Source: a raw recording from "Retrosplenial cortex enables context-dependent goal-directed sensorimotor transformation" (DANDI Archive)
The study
Thirsty head-fixed mice learn to lick for water after a brief single-whisker deflection, but only during one of two background noises; licking after a tone is always rewarded. The authors image the left dorsal cortex through the cleared skull to ask how context changes the flow of cortical activity from sensation to movement.

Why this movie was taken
It is one of many control sessions. Awake mouse PB198 carries a calcium-insensitive red marker, inferred to be tdTomato, so brightness reports blood, movement or stray light, not calcium. A blue laser is aimed at one site per trial; the mouse probably lacks ChR2. Grey shows change from baseline, -1.3% (black) to +4.7% (white), without haemodynamic, motion or bleaching correction. Anterior is right, lateral up, midline along the bottom; the top right corner is outside the brain. Four 5 s trials are joined, so the picture jumps at 5, 10 and 15 s. Each frame averages five raw frames (0.1 s). Pixels are 27.8 µm; single cells are not resolved. Pink noise plays (whisker not rewarded). Whisker deflections: 6 and 16 s; trials without stimulus: 1 and 11 s. Laser: 1-2, 11-12 and 16-17 s just off the left edge; 6-7 s at x 83%, y 89%.

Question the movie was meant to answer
What brightness changes, if any, appear with the laser, whisker stimulus or movement when the marker does not report calcium, and where?

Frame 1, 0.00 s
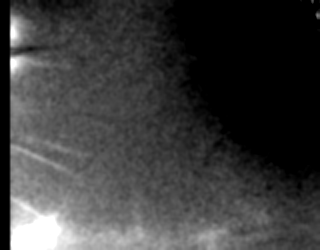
The system is the left dorsal cortex of an awake mouse, a sheet of neurons, glia and blood vessels viewed through cleared skull. In the trained circuit, a whisker deflection is expected to excite barrel cortex via the thalamus, then secondary somatosensory and frontal motor areas that help turn touch into licking. Neurovascular coupling follows within about a second, as arterioles dilate and bring more blood to active tissue.

Here the inferred tdTomato does not sense calcium, so it works as a fairly constant lamp inside the tissue. Haemoglobin absorbs its light, so extra blood should dim it; brain movement shifts vessel edges, and the laser may add stray light. The session therefore probes what mimics neural activity.

No stimulus or laser has arrived yet, and the pink noise tells the mouse that whisker touch is unrewarded. Central cortex sits close to baseline, but the anterolateral third, reaching tongue and jaw motor cortex, is below the dark limit, and the posteromedial corner is saturated. In other recordings of this mouse, licking bouts bring the same pairing, so the animal may already be moving or holding a shifted posture, though nothing here shows licking. Thin posterior lines resemble surface vessels and probably reflect small brain shifts or altered vessel blood content. Such pre-stimulus departures cannot be evoked responses.

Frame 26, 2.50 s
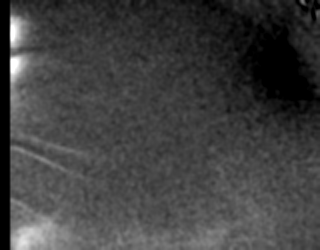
The cortex shows no discrete activation-like patch in this trial without a whisker stimulus, but its edges fluctuate. The posteromedial glow loses about half its strength by 0.3 s, before the laser, partly returns by 0.6 s and keeps varying, so slow bleaching is an unlikely cause. The anterolateral dimming shrinks until 0.8 s, regrows at 1.0-1.1 s until it again covers the anterolateral third, then retreats unevenly to a small patch.

Such fast, broad swings probably reflect tissue motion or changing shade from a facial or body movement. Blood volume may contribute, but behaviour is not visible. The regrowth coincides with laser onset, so the light could have prompted a movement, but an equally large swing at 0.1-0.3 s had no trigger. The vessel-like lines stay in place, so any lateral shift is smaller than a vessel's width.

During the laser, the cortex gains no uniform brightness; central cortex dips by about 0.5% at 1.1-1.2 s and recovers while the laser is still on. The posterolateral patches strengthen from 1.3 s and peak near 1.9 s, but were already bright at 0 s and stay bright at 2.5 s, after laser offset. Direct laser light alone therefore cannot explain them.

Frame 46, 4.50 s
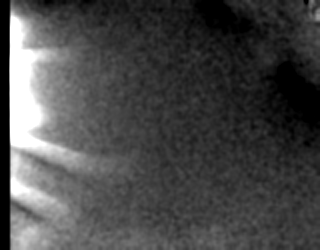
The animal probably makes two movements, each shifting the posterior cortex or its overlying tissue, with neither laser nor whisker stimulus on. At 2.8-3.0 s the posterior margin drops from bright to below the dark limit, the midline and posteromedial corner flash, and the surface vessels take dark lateral and bright medial flanks. Dark, blood-filled vessels displaced laterally would do this. The offset persists to 4.3 s, so the mouse probably holds a new posture. It then reverses within 0.1 s: by 4.4-4.5 s the posterior margin saturates, bright flanks turn dark and dark flanks brighten. Dilation would instead tend to dim a vessel and both its edges, and would hardly swing this fast.

The anterolateral margin follows a related but different course. Its darkness spreads back over the anterolateral third at 3.0-3.1 s, vanishes within 0.1 s and leaves a bright streak at 3.2 s, while the posterior offset remains. The margin darkens again briefly at 4.2 s and at 4.5 s. A separate source, perhaps facial movement or changing shade, is therefore plausible, though behaviour is unseen.

Central cortex stays near baseline, so motion without calcium sensing can mimic strong activity, mainly at the margins and midline.

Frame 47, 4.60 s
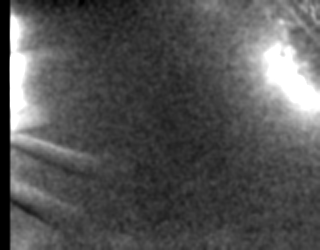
The anterolateral margin, probably near the frontal and orofacial motor cortex, flips from below the dark limit to saturated within 0.1 s, a swing of at least 6%, with no laser or whisker stimulus. tdTomato cannot report firing here, and arterioles usually take several tenths of a second to change blood volume appreciably, so neither neural calcium nor haemodynamics explains it well. A sudden body or facial movement probably shifted tissue at the brain's edge or changed its lighting: the bright band replaces the dark one in nearly the same place, a graded halo spreads into adjacent cortex, and fine lines sharpen outside the brain.

Meanwhile the posterior glow narrows, but its surface vessels keep bright lateral and dark medial flanks. The posterior cortex therefore has not reversed its displacement, which supports a partly separate anterior source. Central cortex barely changes. In a calcium-sensor mouse, this burst could pass for movement-related frontal activity.

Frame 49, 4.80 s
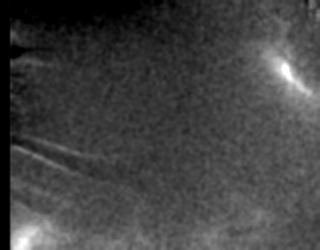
The cortex is probably settling back from two separately timed movements, because its anterior and posterior margins recover in sequence. The anterolateral band shrinks to a small core by 4.7 s while the posterior margin stays saturated; that margin then falls to or below baseline by 4.8 s. The anterior source is already nearly gone, leaving a thin streak that sharpens slightly. This strengthens the case for partly independent sources.

The surface vessels change along with the posterior collapse: the more lateral one swaps its bright-and-dark flanks for a dark core between two bright edges. A simple sideways return should only have weakened the flanks, so the tissue may also have moved in depth, sharpening the vessel. Constriction could brighten the edges but would not darken the core, and blood volume rarely changes this fast.

The posterolateral margin darkens as the posteromedial corner brightens, so the posterior cortex has not simply returned to its resting position. Central cortex stays near baseline, with no laser or whisker stimulus on.

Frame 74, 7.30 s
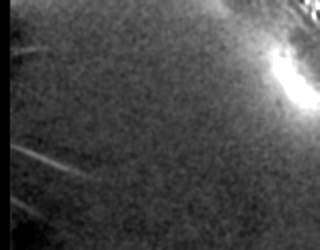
The mouse probably moves twice in this new trial, once before the whisker deflection and again about 1.1 s after it. At 5.5-5.8 s the posterior margin falls below the dark limit, the main medial vessel gains a dark lateral flank and the midline glows briefly, which fits a short lateral shift. Most of the cortex then dips at 5.9 s. The deflection and laser at 6 s therefore meet a brain that is still settling, and the diffuse lateral and anterolateral brightening from 6.0 to 6.7 s is probably mostly rebound; it is too broad for a whisker map.

Barrel cortex shows no discrete patch after the deflection, in line with tdTomato mice in a related whisker task, which gave no clear whisker response [PMC8285666]. The anteromedial laser target shows no clear spot during illumination, so direct laser light adds little there.

At 7.0-7.1 s, as the laser ends, the posterior margin darkens again. The anterolateral band follows, saturating by 7.2-7.3 s, when fine lines sharpen outside the brain and the posterior margin is already recovering. The spontaneous 4.6 s burst had the same place and form, so neither whisker input nor laser is required, although either could have prompted this movement. Blood loss could brighten tdTomato, but would hardly do so this abruptly.

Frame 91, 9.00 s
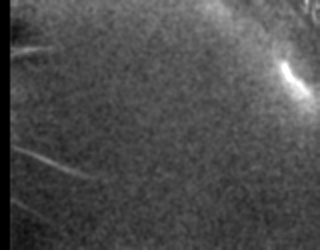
The brain edge is probably settling after a movement that peaks near 7.4 s, 1.4 s after the whisker deflection, but the mouse has not come fully to rest. The anterolateral band widens until 7.4-7.5 s, then shrinks along the same margin to a thin streak by 8.7 s and strengthens again by 9.0 s with no new stimulus or laser. A single evoked response would more likely decay smoothly, so a second small movement or change in facial posture is the likelier cause.

The posteromedial corner changes faster. It brightens at 7.4 s together with the peak of the band, is dark at 7.6 s, bright by 7.8-7.9 s, near baseline at 8.2 s, bright again at 8.4-8.7 s and dark at 8.9-9.0 s. It neither follows nor consistently opposes the anterior band, so a simple tilt of the whole brain explains little of it and a partly separate posterior motion remains likely.

The posterior vessel lines stay bright throughout, which suggests a sustained small displacement or lower vessel blood content. Barrel and central cortex vary together by only a few tenths of a percent up to 3 s after the deflection, so no localised haemodynamic dimming is detectable in this single trial.

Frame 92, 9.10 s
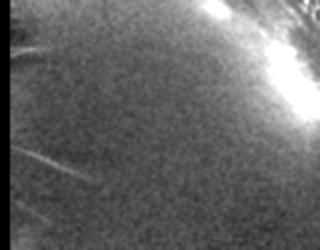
The mouse probably makes another abrupt movement, and the streak that had been strengthening at 9.0 s now looks like its onset. Within 0.1 s the anterolateral brain edge grows from that thin streak into a broad saturated band, and a second saturated patch appears farther lateral along the same margin. This is 3.1 s after the whisker deflection and about 2 s after laser offset, so a renewed movement fits better than a delayed touch response. tdTomato cannot report firing, and blood volume rarely changes this fast.

A graded halo spreads into adjacent frontal cortex without outlining a cortical area, as expected from scattered light or altered shading at the edge. The posterior vessels barely change, so the whole brain probably did not shift far. The posteromedial corner brightens slightly along with the anterior band this time, further evidence that the two have no fixed relation, and the still vessels favour a local source, perhaps facial movement. Central cortex stays near baseline.

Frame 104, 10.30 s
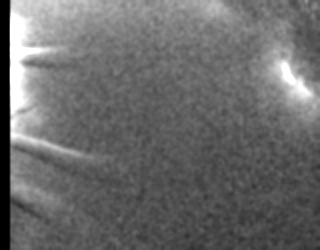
The brain probably undergoes its largest displacement so far late in the second trial, over 3 s after the whisker deflection. The anterolateral band first shrinks at 9.3 s. At 9.4 s it breaks into a compact bright focus beside a small dark patch, just as the posterior margin falls far below baseline and the posteromedial vessels take dark lateral and bright medial flanks; by 9.6 s the band is broad again. Such paired flanks fit dark, blood-filled vessels shifting laterally together, whereas dilation would darken both sides. The two ends changing together show that not every edge burst has a purely local facial source.

A glow along the midline and in anteromedial frontal cortex appears at 9.4 s and is gone by 9.7 s. It could pass for frontal motor activity, and tdTomato mice in a related task also gave positive midline and frontal signals [PMC8285666]. The vessel shift persists to 9.9 s, so the mouse may have held a new posture.

The reversed flanks and saturated posterior margin at 10.1 s belong to a new trial and do not show recovery. They change little by 10.3 s, suggesting a steady offset from baseline. The posterior glow lies near the coming laser site but precedes laser onset, so it cannot be laser-evoked.

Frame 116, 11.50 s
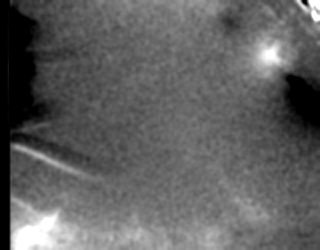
The mouse probably makes a strong movement early in this no-whisker laser trial, pushing the brain laterally about half a second after laser onset. The posterior margin and vessels hold steady through 11.3 s, already 0.3 s into illumination at the nearby site, so stray laser light adds little there. By 11.5 s that margin drops from saturated to below the dark limit, and the medial vessels swap bright lateral and dark medial flanks for the reverse. A haemodynamic response would hardly reverse so much within 0.2 s.

The anterolateral band, fading until 10.8-10.9 s, saturates by 11.2-11.3 s, before the posterior shift. It then turns dark, leaving a bright focus farther lateral, which suggests that facial or edge movement can lead a larger brain displacement.

The pattern closely repeats 9.4 s: dark posterior margin, midline glow, and a compact bright focus beside a dark patch at the anterolateral edge. A stereotyped movement or posture probably produces it. Central cortex shows no discrete patch, although a faint anteromedial patch could pass for frontal activity. The laser may have prompted the movement, since the edge begins to brighten 0.2 s after onset, but the 9.4 s event occurred without it.

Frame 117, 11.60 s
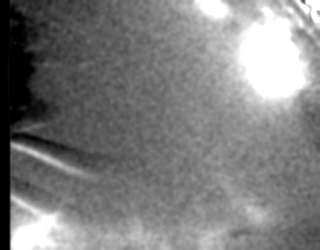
The mouse is probably still in the same bout of movement, and its anterolateral brain edge shifts again while the posterior cortex holds its new position. Within 0.1 s the small bright focus there swells into a broad saturated patch, the dark area beside it returns close to baseline, and a second patch saturates farther lateral, where a dark spot had been. Neither blood volume nor tdTomato would swing this fast, and the laser is aimed far away beyond the posterior margin, so movement or changed lighting at the edge fits best.

The posterior vessels keep dark lateral and bright medial flanks, slightly sharper than before, and the posterior margin stays mostly dark, so the lateral displacement persists. An anterior burst without posterior reversal again favours a partly local source, perhaps the face. It also qualifies my 11.5 s idea that edge movement leads brain displacement, since here it also follows.

The halo brightens adjacent frontal cortex, and the faint anteromedial patch persists. Either could pass for motor activity in a calcium-sensor mouse.

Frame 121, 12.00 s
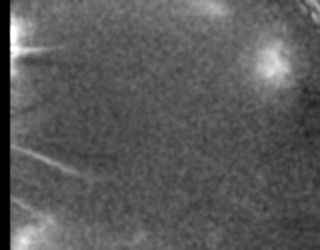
The brain is probably relaxing from its lateral displacement, with posterior cortex recovering before the anterolateral edge. The posterolateral margin turns from dark to bright by 11.7 s, and the medial vessels lose their dark lateral flanks by 11.8 s. The anterolateral band widens at 11.7 s, narrows, then collapses to an unsaturated patch at 12.0 s. That collapse coincides with scheduled laser offset, but earlier bursts rose and fell without the laser, and posterior recovery began while it was on.

The return is incomplete: the medial vessels keep thin bright medial edges, whereas a posterolateral vessel shows a bright lateral and dark medial flank. Tilt or uneven deformation fits better than one rigid shift.

The faint anteromedial patch is almost gone by 11.7 s as the vessels relax, suggesting it too was a motion artefact. Central cortex falls by about 0.8% from its 11.6 s peak, but only back to its level of 0.7% before the movement at 11.3 s. This is therefore the end of a brief movement-related brightening, not evidence of extra blood.

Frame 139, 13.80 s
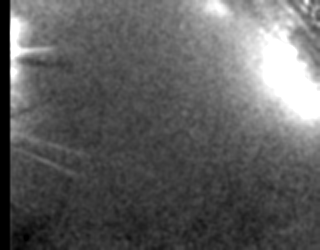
The mouse probably makes a brief movement just after the laser, shifts slowly back, then moves abruptly again, ending with a burst at the anterolateral edge from 13.6 s without a whisker stimulus. At 12.2 s the edge and a second focus farther lateral saturate, then a dark patch replaces the edge signal by 12.4-12.5 s. From 12.3 to 13.2 s the main medial vessel's bright edge passes from its medial to its lateral side, while the posteromedial corner fluctuates and finally darkens. By 13.5 s both reverse and the anterolateral streak turns dark; at 13.6 s that edge saturates, and by 13.8 s the corner is dark again and the vessel shows two bright edges. The posterolateral vessel keeps its bright lateral flank, so the brain probably tilts or deforms unevenly.

A faint anteromedial streak reappears with the 13.5 s vessel shift, supporting my motion-artefact reading.

Central cortex dips by about 0.9%, from 0.7% at 11.9 s to a minimum at 12.4 s, and is back by 13.1 s. Nearly all of the cortex dims together, and the recovery runs in step with the rebrightening edge. Changing lighting, scattered light or tissue position therefore fits at least as well as movement-related blood inflow, although central cortex stays bright when the edge darkens again at 13.5 s.

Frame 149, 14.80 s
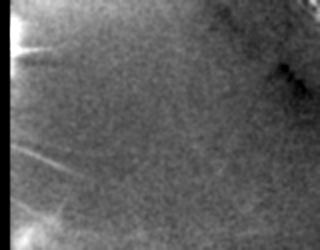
The mouse probably settles slowly from the 13.8 s movement, then moves again abruptly near the end of the trial, almost 3 s after laser offset and without a whisker stimulus. The anterolateral band shrinks steadily until 14.6 s, then the same strip of brain edge turns dark by 14.8 s. Together with this flip, the main medial vessel loses its bright lateral edge but keeps the medial one, and the posteromedial corner turns from dark to bright, revealing fine branching vessels. This fits a small lateral shift or tilt. Neither blood volume nor tdTomato explains so quick a reversal.

The combination resembles 13.5 s, so the brain may return to a favoured position, perhaps a recurring posture. The corner also brightens slightly and darkens again between 14.0 and 14.5 s while the band merely shrinks, so some posterior motion remains separate.

Medial and central cortex brighten gradually as the band fades, so scattered light from the band cannot be the cause. Returning blood volume is possible, but changing lighting or tissue position could do the same.

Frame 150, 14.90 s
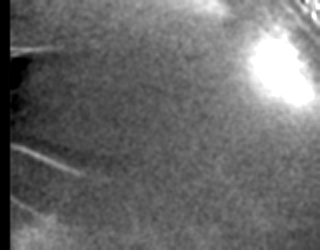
The mouse is probably partway through a rapid movement that now involves both ends of the exposed cortex. Within 0.1 s the anterolateral brain edge changes from mildly dark, with only a thin strip below the dark limit, to a broad saturated patch, a swing of roughly 5% or more, and a second, weaker focus appears farther lateral. The posterolateral margin drops from saturated to dark at the same time. The main medial vessel's bright medial edge strengthens and a dark lateral flank appears, suggesting a small lateral shift as at 9.5 and 11.5 s. The posteromedial corner only dims, so tilt or uneven deformation fits better than one rigid shift.

This weakens my 14.8 s idea of a favoured resting position: the edge was also dark shortly before the bursts at 4.6, 11.6 and 13.8 s. In other recordings of this mouse the edge darkens during licking bouts and is bright before them and again afterwards, so darkness is more likely a movement phase and part of the brightening a return from it.

Without laser or whisker stimulus, and with tdTomato blind to calcium, the frontal halo could still pass for motor activity. Central cortex stays near baseline.

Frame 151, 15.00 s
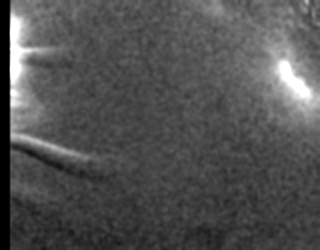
The mouse is now in a new trial, so the apparent posterior flip and shrinking anterolateral band are not recovery from the 14.9 s movement; how that movement ended is not recorded here.

One second before the next whisker deflection and laser, the brain already appears displaced from its baseline position. The main medial vessel and, more faintly, its posterolateral counterpart have bright lateral and dark medial flanks. Dark, blood-filled vessels lying slightly medial to their baseline position would produce this pairing; dilation should darken both sides. The saturated posterior margin and these flanks resemble the start of the previous trial, so the mouse may often begin trials in a similar posture, though two starts are weak evidence.

A saturated anterolateral streak is also present, and medial cortex is slightly below baseline, perhaps from extra blood or altered lighting. Since tdTomato does not report calcium and no stimulus has arrived, these offsets must be discounted before judging any response after 16 s.

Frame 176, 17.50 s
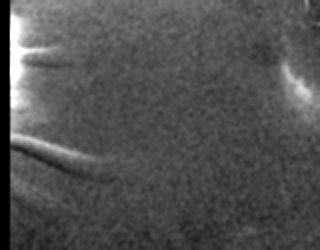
The mouse probably makes two brief movements that disturb the anterolateral brain edge, one before and one straddling the whisker deflection, while the posterior cortex stays displaced. The first broadens the edge band at 15.1-15.3 s, fading by 15.9 s. The second begins as a brightening of the whole cortex, strongest at the midline and posteromedial corner, that starts at 15.9 s, peaks at 16.1 s and collapses by 16.2 s. The edge band then widens from 16.3 s, peaks at 16.5 s and is unsaturated by 17.0 s.

The early rise precedes the deflection and laser, so it cannot be wholly evoked, although either stimulus may have strengthened the movement. In a calcium-sensor mouse the sequence could pass for a broad touch response followed by delayed frontal activity. Barrel cortex shows no discrete patch: it rises and falls with its surroundings.

The main medial vessel keeps its bright lateral and dark medial flanks, losing only a little contrast at 16.0-16.1 s, so no large brain shift like that at 11.5 s follows. The posteromedial corner is dark as each burst begins, at 15.1 and 16.3 s, and brightens slightly as it fades. A brief tilt or shared body movement is plausible, with laser-prompted motion possible but unproven.

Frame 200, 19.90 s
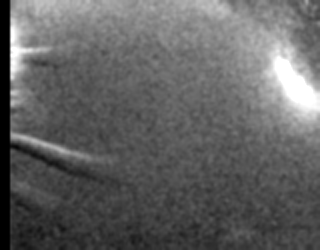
The mouse probably makes two more movements, each disturbing the anterolateral brain edge. After a brief flash at 18.4 s the edge saturates most strongly at 18.7 s, shrinks to a streak, then saturates again from 19.7 s to the end. The bursts begin about 2.4 and 3.6 s after the whisker deflection, with the laser off, so a direct evoked response is unlikely. The main medial vessel keeps its bright lateral and dark medial flanks, so the posterior brain stays displaced, but the posterior margin dims by about half at 18.6-18.7 s and stays dimmer, suggesting a small lasting change in posture or lighting. The posteromedial corner is very dark during the first burst and only mildly dark in the second, again showing no fixed link with the edge.

Central cortex dims by about 0.9%, with most of the cortex. It falls 0.6% between 18.1 and 18.3 s, while the edge is quiet, stays low to about 19.0 s and recovers by 19.5 s. Extra blood absorbing tdTomato light could sustain the dip, but its fast start fits lighting or movement better. Lateral cortex brightens by 19.5 s, before the second burst, so scattered edge light cannot be its only source. Barrel cortex still shows no discrete patch.

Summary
In this awake mouse's left dorsal cortex, the inferred tdTomato cannot report firing, so brightness follows blood, tissue position and lighting. From 0 s, without any stimulus, the cortical margins departed from baseline and fluctuated within tenths of a second, while central cortex stayed within about 1.5%.

The anterolateral brain edge was dark for most of the first 3 s, then brightened abruptly and repeatedly, sometimes after darkening (peaks near 4.6, 7.4, 9.1, 9.6, 11.7, 12.2, 13.8, 14.9, 15.2, 16.5, 18.7 and 19.8 s). Posterior vessels took dark lateral and bright medial flanks when the brain probably shifted laterally (2.9-4.3, 5.7, 9.4-9.9, 11.5-11.7 s), usually with a flash along the midline. They kept the opposite offset through the last trial despite edge bursts. Movement thus probably combines brain displacement or deformation with a more local source at the edge, perhaps the face.

Central cortex also dipped by roughly 0.9% (11.9-13.1 and 18.1-19.5 s), along with most of the cortex. Barrel cortex showed no discrete response after either whisker deflection. Joins at 5, 10 and 15 s are not physiological events.

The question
The movie answers it partly. Large changes occur without calcium sensing, mainly at the anterolateral edge, posterior margin, vessels and midline (2.9, 4.6, 5.7, 9.4, 11.5, 14.9, 19.8 s). Many occur with laser and whisker stimulus off, so neither is required. Movement is the likeliest cause, but behaviour is not visible. Changes near laser or stimulus times (1.0-1.1, 7.0-7.1, 11.2, 16.0-16.5 s) could be prompted movements or coincidences.

The whisker deflections evoke no discrete barrel-cortex patch (6-9, 16-19.9 s), as in tdTomato mice in a related task, which also gave positive midline and frontal signals [PMC8285666]. The anteromedial laser target shows no clear spot (6.1-6.9 s), and the posterior site adds little before movement (11.0-11.3 s). Weak stray light or small haemodynamic responses cannot be excluded from four single trials, two with whisker deflection.

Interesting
1. The anterolateral edge and posteromedial cortex may track orofacial movement. In two other recordings of this mouse, the edge and lateral cortex darken and the midline and posteromedial corner saturate around licking, starting before the first detected lick; the edge is bright before and again after. The first 3 s here resemble that state, so some bright bursts may be returns from it or overshoots. Confidence is moderate, because no lick is recorded here. Synchronised facial video and jaw muscle recordings, plus masking stray light, would test it.

2. Posterior vessels hold displaced positions for a second or more, and nearly the same pattern recurs at 9.4 and 11.5 s. Head-fixed mice adopt different resting postures [PMC8802326], so posture may set how this brain lies under the skull. I am fairly confident of displacement, but less so of deformation. Tracking vessels in raw frames, with body video, would separate rigid shift, tilt and defocus.

3. Central cortex dips and recovers over about a second, but the falls begin within a few tenths of a second and involve most of the cortex. The first recovers in step with the edge; the second starts while the edge is quiet. Lighting or movement is at least as likely as blood inflow, and confidence in blood is low. Reflectance imaging at haemoglobin-sensitive wavelengths, aligned to movement across many trials, would test it.

